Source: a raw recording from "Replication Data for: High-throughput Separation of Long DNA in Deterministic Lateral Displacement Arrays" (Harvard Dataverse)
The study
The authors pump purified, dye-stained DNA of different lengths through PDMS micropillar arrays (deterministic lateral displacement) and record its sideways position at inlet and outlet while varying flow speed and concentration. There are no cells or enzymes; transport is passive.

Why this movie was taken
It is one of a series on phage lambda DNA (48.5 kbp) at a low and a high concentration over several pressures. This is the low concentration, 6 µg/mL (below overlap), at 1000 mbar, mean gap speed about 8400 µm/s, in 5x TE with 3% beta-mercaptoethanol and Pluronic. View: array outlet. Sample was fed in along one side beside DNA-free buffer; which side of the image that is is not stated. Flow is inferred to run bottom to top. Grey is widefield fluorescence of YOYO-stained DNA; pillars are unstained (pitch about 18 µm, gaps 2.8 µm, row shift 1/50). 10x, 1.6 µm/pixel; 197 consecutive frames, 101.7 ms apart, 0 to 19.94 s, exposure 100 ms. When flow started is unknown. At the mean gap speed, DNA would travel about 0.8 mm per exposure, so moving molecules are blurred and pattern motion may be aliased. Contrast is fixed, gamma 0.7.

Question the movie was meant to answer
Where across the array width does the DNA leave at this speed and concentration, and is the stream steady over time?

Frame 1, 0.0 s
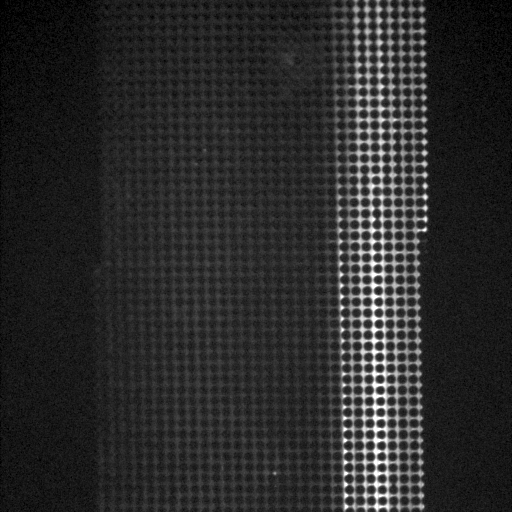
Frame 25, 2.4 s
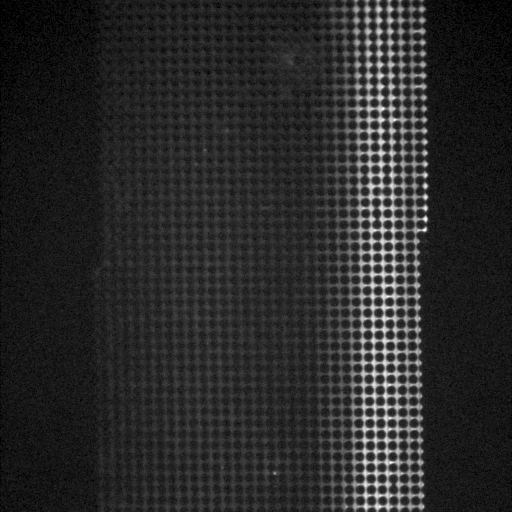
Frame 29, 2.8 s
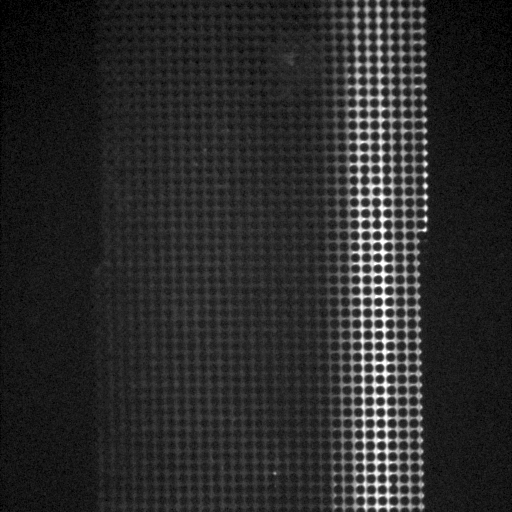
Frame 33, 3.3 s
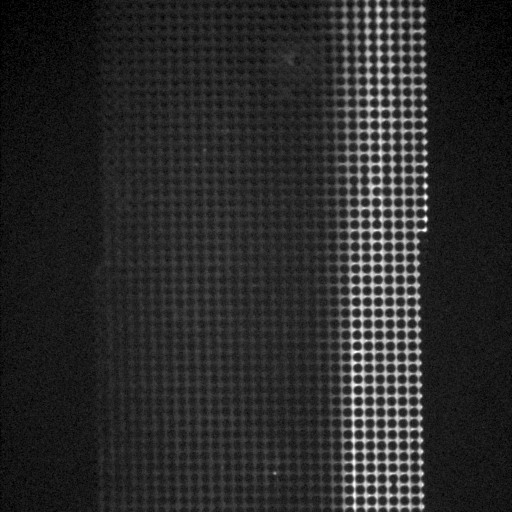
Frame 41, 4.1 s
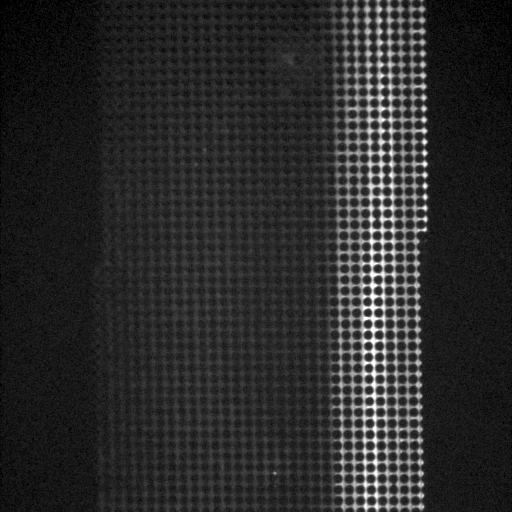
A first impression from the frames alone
DNA is repeatedly concentrated into a core at the expense of both flanks, which a simple wobble of the feed boundary should not do. Seen: the band alternates between a nearly even load (3.3, 7.9, 14.0, 17.9 s) and a core of one to three lanes (4.1, 9.8, 11.4, 13.5, 16.1 s). In several focusing events the wall-side lanes dim along with the outer lanes, while notes put total variation near 5% and lane variation near 13%. Known: sideways motion of an interface between a uniform sample and buffer moves the buffer-side edge, but it cannot raise DNA above the fed concentration or empty lanes deep inside the sample. Inference: either DNA migrates across streamlines and is concentrated upstream (elastic stress, partial bumping, shear migration), or the feed is already non-uniform. This separates the two explanations the notes leave tied, and is notable at 6 µg/mL, below overlap.

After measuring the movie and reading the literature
DNA lanes flicker; core focusing is not detected
In one recording of DNA flowing through a pillar array, lanes brighten and dim by about a tenth as patches drift past with the flow, but the centre does not measurably gain DNA at the expense of both sides more often than chance would give.

Long DNA leaving this sorting array runs as a band of about nine lanes between pillars, near the wall. The first reader saw the band alternate between evenly loaded and focused, and inferred that DNA is gathered into a core at the expense of both flanks. The decisive controls, an inlet recording, a co-fed dye and an intensity calibration, are not available, so cause and absolute concentration stay open.

The flicker is real. Each lane varies by 11-19% and the whole band by 5%, with near-perfect agreement between odd and even row bands.

Focusing is not detected as a distinct behaviour. Core load is uncorrelated with wall-side and border load (both r = -0.09, inside null). Frames with bright core and both flanks dim number 12 of 197, where time-shifted groups give 4-18. The flank-on-core slope is -0.14, within null; full exchange would be -1. Artificial exchange of 20% of core load is always detected, 10% in 70% of trials, 5% hardly ever. Three of five frames named as focused fit, one weakly, and one of four named as even. Some signs lean the first reader's way, including a weak slow component, but none of those tested passes its null. The total variance, once correlated neighbours are kept together, is neutral (0.97 of expectation). The contrast between 5% and 13% is mostly averaging over weakly correlated lanes.

What the movie does show is drift. The pattern at the bottom reappears 728 um downstream with correlation 0.84, no sideways shift, at 2.9 mm/s. A wider search peaks at zero shift, far above a null maximum of 0.11. The 500 mbar movie does the same at 1.4 mm/s; the 200 mbar movie drifts at 0.5 mm/s with a small sideways shift. The first two speeds match what the listed gap speeds imply (inference). Most of the pattern is therefore already present upstream of the view. Whether it comes from the feed, clumps, or migration earlier in the array is untested.

The first reader was right that a wobbling boundary fits poorly here, although at 200 mbar opposite flanks do anti-correlate, just beyond null. Failing wobble does not favour migration.

None of four other movies shows core-flank exchange; the two concentrated ones lean the opposite way. The source paper, the nearest work opened, describes instabilities in semidilute T4 DNA and calls the dilute T4 stream stable; later papers report waves above overlap. What remains is passive flicker at dilute concentration, and a caution about reading patterns from chosen frames.

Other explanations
1. Wobble of the feed boundary: unlikely as main cause here (about 5-10%). Shift mode holds 12.6% of lane variance, about 11% by chance (no surrogate run); flanks are not anti-correlated (+0.16). Against dismissing it generally: at 200 mbar wall-border r is -0.46, just outside null (-0.43 to +0.53), 1 of 3 dilute movies, uncorrected for multiple tests.
2. Intermittent migration into a core upstream: about 5-8%. For: 3 of 5 named frames, weak negative slope. Against: all within null, 0 of 4 other movies. Exchange of 5% of core load is below detection.
3. Slow breathing: about 5%; signs right, within null.
4. Molecule counting noise: probably too small. Inference: thousands of lambda molecules per lane per frame at 6 ug/mL (10 um depth assumed), about 2% SD against 11%. Clumps or uneven mixing are possible; positive skew of the two outer border lanes (1.3, 1.5) is suggestive only.
5. Projection, averaging or excerpting: widefield sums over channel depth and each exposure covers about 0.3 mm of travel, which blurs patches along the flow and could hide events within an exposure, but cannot produce a travelling pattern with pressure-dependent speed. Averaging nearly uncorrelated lanes produces most of the '5% total versus 13% lane' contrast (4.35% expected). The first reader's alternation probably comes from choosing frames. The movie is the whole recording; 20 s limits slow modes.

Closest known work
Nearest: PMC9611613 (opened as the record). Same device and data set; reports undulating streams and along-stream concentration variation for semidilute T4 DNA. Differs: other DNA, above overlap, stream moves as a whole.
PMC10893274 (opened, passages): lambda DNA at 400 ug/mL, C/C* about 4, device-scale waves and zig-zags in unsorted pillar arrays; this movie is at C/C* about 0.065, with no coherent wave seen.
PMC10603618 (opened, passages): waves of lambda DNA above overlap among triangular pillars; other regime.
PMC5827740 (search result only): particles in viscoelastic fluid in DLD arrays.
Left as new: only a quantified passive lane flicker in dilute lambda DNA, of unknown and possibly trivial origin.

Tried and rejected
Principal components (first three 26, 20, 18%; none is core against both flanks). Independent-lane null for the contrast index: observed 0.114 exceeded its upper limit 0.099, but that null destroys neighbour correlation; the group-preserving null (0.091-0.118) contains it. Variance ratio 1.40 as evidence against exchange: withdrawn as a stand-alone argument, since within-group correlation inflates it; regrouped value 0.97 is neutral. Lane-locked speed estimate inconsistent because lanes tilt across streamlines; replaced by the image-frame estimate. In the two 117 ug/mL movies the best shift reached the search limit (4 px) and r fell to 0.37-0.38 at 728 um, so advection there is not interpreted. Lanes are not fully independent: wall-side neighbours correlate at 0.50 and 0.63 and the two outermost wall lanes stay correlated for about 6 frames (0.52), an unexplained slower component. Script errors in checks (cut short) and 27 (missing files) were rerun in a check.

